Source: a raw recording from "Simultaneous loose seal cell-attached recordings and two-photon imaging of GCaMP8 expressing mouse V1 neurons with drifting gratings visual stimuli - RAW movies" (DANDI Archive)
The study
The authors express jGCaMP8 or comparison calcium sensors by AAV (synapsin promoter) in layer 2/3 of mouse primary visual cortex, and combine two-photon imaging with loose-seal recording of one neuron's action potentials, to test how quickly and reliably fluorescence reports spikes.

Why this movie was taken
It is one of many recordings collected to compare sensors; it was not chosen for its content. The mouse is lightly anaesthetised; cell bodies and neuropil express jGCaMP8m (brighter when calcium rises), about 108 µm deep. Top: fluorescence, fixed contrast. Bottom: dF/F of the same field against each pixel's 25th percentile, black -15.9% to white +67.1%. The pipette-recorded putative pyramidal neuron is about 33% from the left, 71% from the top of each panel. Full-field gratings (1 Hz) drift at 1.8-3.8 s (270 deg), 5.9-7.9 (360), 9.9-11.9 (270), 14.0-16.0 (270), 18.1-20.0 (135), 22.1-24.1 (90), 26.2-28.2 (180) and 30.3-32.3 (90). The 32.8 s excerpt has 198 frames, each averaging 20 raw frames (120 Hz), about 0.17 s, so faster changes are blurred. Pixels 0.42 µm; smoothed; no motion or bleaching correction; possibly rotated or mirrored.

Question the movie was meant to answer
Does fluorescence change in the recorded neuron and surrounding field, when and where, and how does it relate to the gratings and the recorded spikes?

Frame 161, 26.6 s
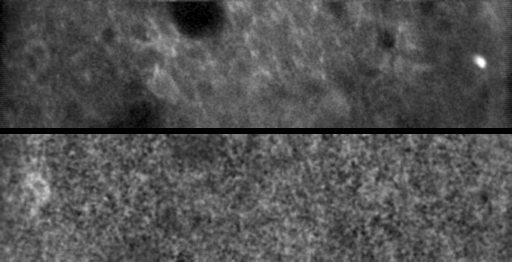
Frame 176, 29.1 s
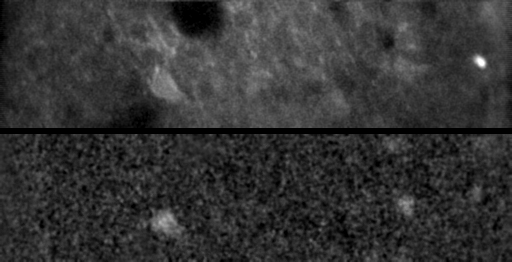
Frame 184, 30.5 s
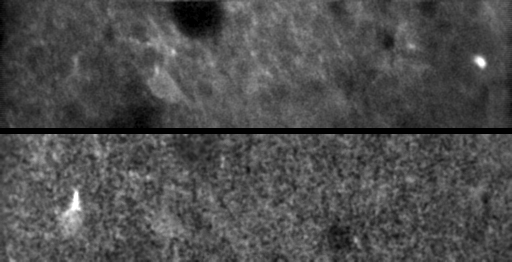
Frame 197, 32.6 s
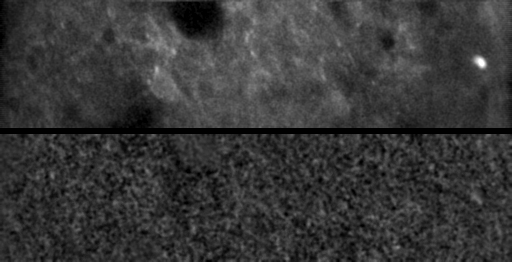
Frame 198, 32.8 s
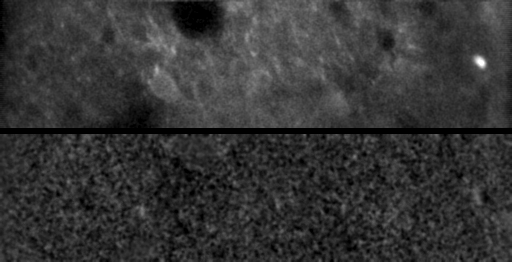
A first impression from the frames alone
The lower soma turns into a dark hole during the 180- and second 90-degree gratings, having been active in all three 270-degree ones. Seen: this soma is a dark patch in dF/F at 27.1, 28.0, 29.0 and 30.5 s, and probably at 22.5 s. At 29.0 s it is darker than tissue that is itself fairly quiet, so lacking the neuropil rise may not fully explain it. Its raw outline also looks fainter there than at 12.2-17.3 s. The notes do not describe this. Inference: a neuron with some ongoing firing may be suppressed by non-preferred directions, with calcium falling below its usual level. Excitation by 270 and suppression by 90 would suggest direction opponency. A small depth shift taking the soma out of focus is a serious alternative.

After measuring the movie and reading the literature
Dark cell body mostly reflects brighter surroundings
One cell body looks like a dark hole in the processed movie mainly because the tissue around it brightens while the cell itself does not respond; a small true dimming seen once, after one grating, remains unexplained, and two gratings drifting at 90 degrees made the cell brighter rather than silencing it.

The tests that would settle suppression cannot be run: there is one 180-degree trial, no spike record from this soma, no depth stack, and no other movie of this cell.

A soma low in the field turns into a dark hole in dF/F around the 180-degree grating. The hole is real in that panel: 8 of 8 measured frames from 26.5 to 30.0 s are 3.2-4.6 standard deviations below comparable patches. Around the 90-degree gratings it is marginal (z about -2) and fades within them.

In raw fluorescence the soma brightens in 3 of 3 of these gratings. After neuropil correction at 0.8, the authors' value for such movies, it responds to 270 (3 of 3), to 360 (1 of 1) and to 90 (2 of 2), and not to 180. The 90 responses stay positive at every coefficient from 0.7 to 1.1. Opponency between 270 and 90 is contradicted.

Most of the hole during the gratings follows from contrast. If the soma's own signal is frozen and only neuropil changes, the predicted hole at 26.5-28.2 s is -10.9% against -11.8% seen. With a coefficient of 1.0, which this soma's own slopes allow (0.73-1.09), the prediction is -7.9%, leaving a third unexplained. The corrected change during 180 lies within control patches throughout. The pipette-recorded neuron makes a milder hole in 4 of 4 spike-free windows, so a hole needs no suppression of firing, although only one of those had a clean pre-period. In other movies 33 of 224 cell-trials and 11 of 28 somata show the pattern, mainly with jGCaMP8m. An inflated percentile baseline, which I first suspected, was tested and does not matter.

One part is not explained that way. At 28.4-30.2 s, mostly after the grating, the soma dims by 16-22 corrected units, lower than 300 of 300 control patches, 3-5% below its earlier quiet levels, and in the shape of the soma. The first reader was right that the missing neuropil rise does not fully explain 29.0 s. This is seen once, in one cell. Suppression linked to 180, a spontaneous lull and a small focus change are all open; a bright spot shows slight residual movement between the same windows.

Strong grating-driven neuropil in lightly anaesthetised mouse V1 is published (PMC5519560), and true negative deviations are known elsewhere (PMC7815594; PMC7591255). The passages read in the source paper do not report this soma. Seen: the hole, the raw rise, the 90 responses, the late dip. Untested: the cause of the dip.

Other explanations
1. Calcium suppression below ongoing level linked to the 180 grating (about 20%). For: the late dip beats 300 of 300 patches, is soma-shaped, and recovers. Against: 1 trial; lowest after, not during, the grating; corrected change during it is +3 to -15, within controls. It needs repeated 180 trials with spikes from this cell, which cannot be run here.

2. Suppression by 90, or 270/90 opponency (about 2%). Against: 2 of 2 trials of 90 give positive corrected responses at every coefficient and ROI. In the first 0.6 s the change is +8 to -9, so no consistent early suppression either.

3. Slow spontaneous fall of ongoing activity unrelated to the grating. Fits the slow decline of the corrected trace from about 24 to 30 s and cannot be told from rival 1. About 35% for the late dip.

4. Depth or local shift (about 30% for the late dip). In-plane shift is at most 0.4 px, but it drifts slowly, and the bright spot at the right shows a bright/dark pair between the same time windows, so small residual movement exists. Sharpness and template correlation of a nearby region were not abnormal but vary with activity, so they are weak tests. No z-stack.

5. Bleaching. Median late/early control ratio is 1.00.

6. Noise. Excluded for 26.5-30.0 s; not for 22.5 and 30.5 s singly.

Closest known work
- PMC5519560 (opened), nearest: mouse V1 L2/3 neuropil responds to gratings more strongly and reliably than somata, especially under light anaesthesia, and must be subtracted. Same: why a silent soma sits below its surround. Differs: GCaMP6s/OGB, no dark-hole display. Nothing is left as new for the hole; only the single late dip is not covered.
- PMC5823956 FISSA (opened): neuropil subtraction can create false negative somatic signals; here the contrast arises already in dF/F.
- PMC7815594 (opened): real negative deviations when tonically active neurons are inhibited; zebrafish data.
- PMC7591255 (opened): mouse V1 VIP neurons suppressed by some directions and contrasts; here cell type is unknown and 270 and 360 excite it.
- PMC8032960 (abstract opening only): choice of F0 changes interpretation; here a quiet-time F0 did not change the hole.

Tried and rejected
- Inflated 25th-percentile baseline as a cause of the hole: rejected by my own test, and a 5th-percentile or 0-1.8 s baseline leaves the hole at 28.0 s at -17.2 and -10.4%.
- Suppression by 90: rejected, 2 of 2 trials positive.
- Display clipping: annulus black fraction 0-0.02 in hole frames.
- General dimming or bleaching: rejected by control patches.
- Noise for the late dip: rejected, 0 of 300 patches as low.
- Not possible: depth estimate, spikes of this soma, repeated 180 trials, other movies of this cell.
- Processing: the dF/F projection creates most of the hole. Averaging 20 frames cannot, and the late dip is present in the top (raw) panel. The one excerpt limits the number of trials.

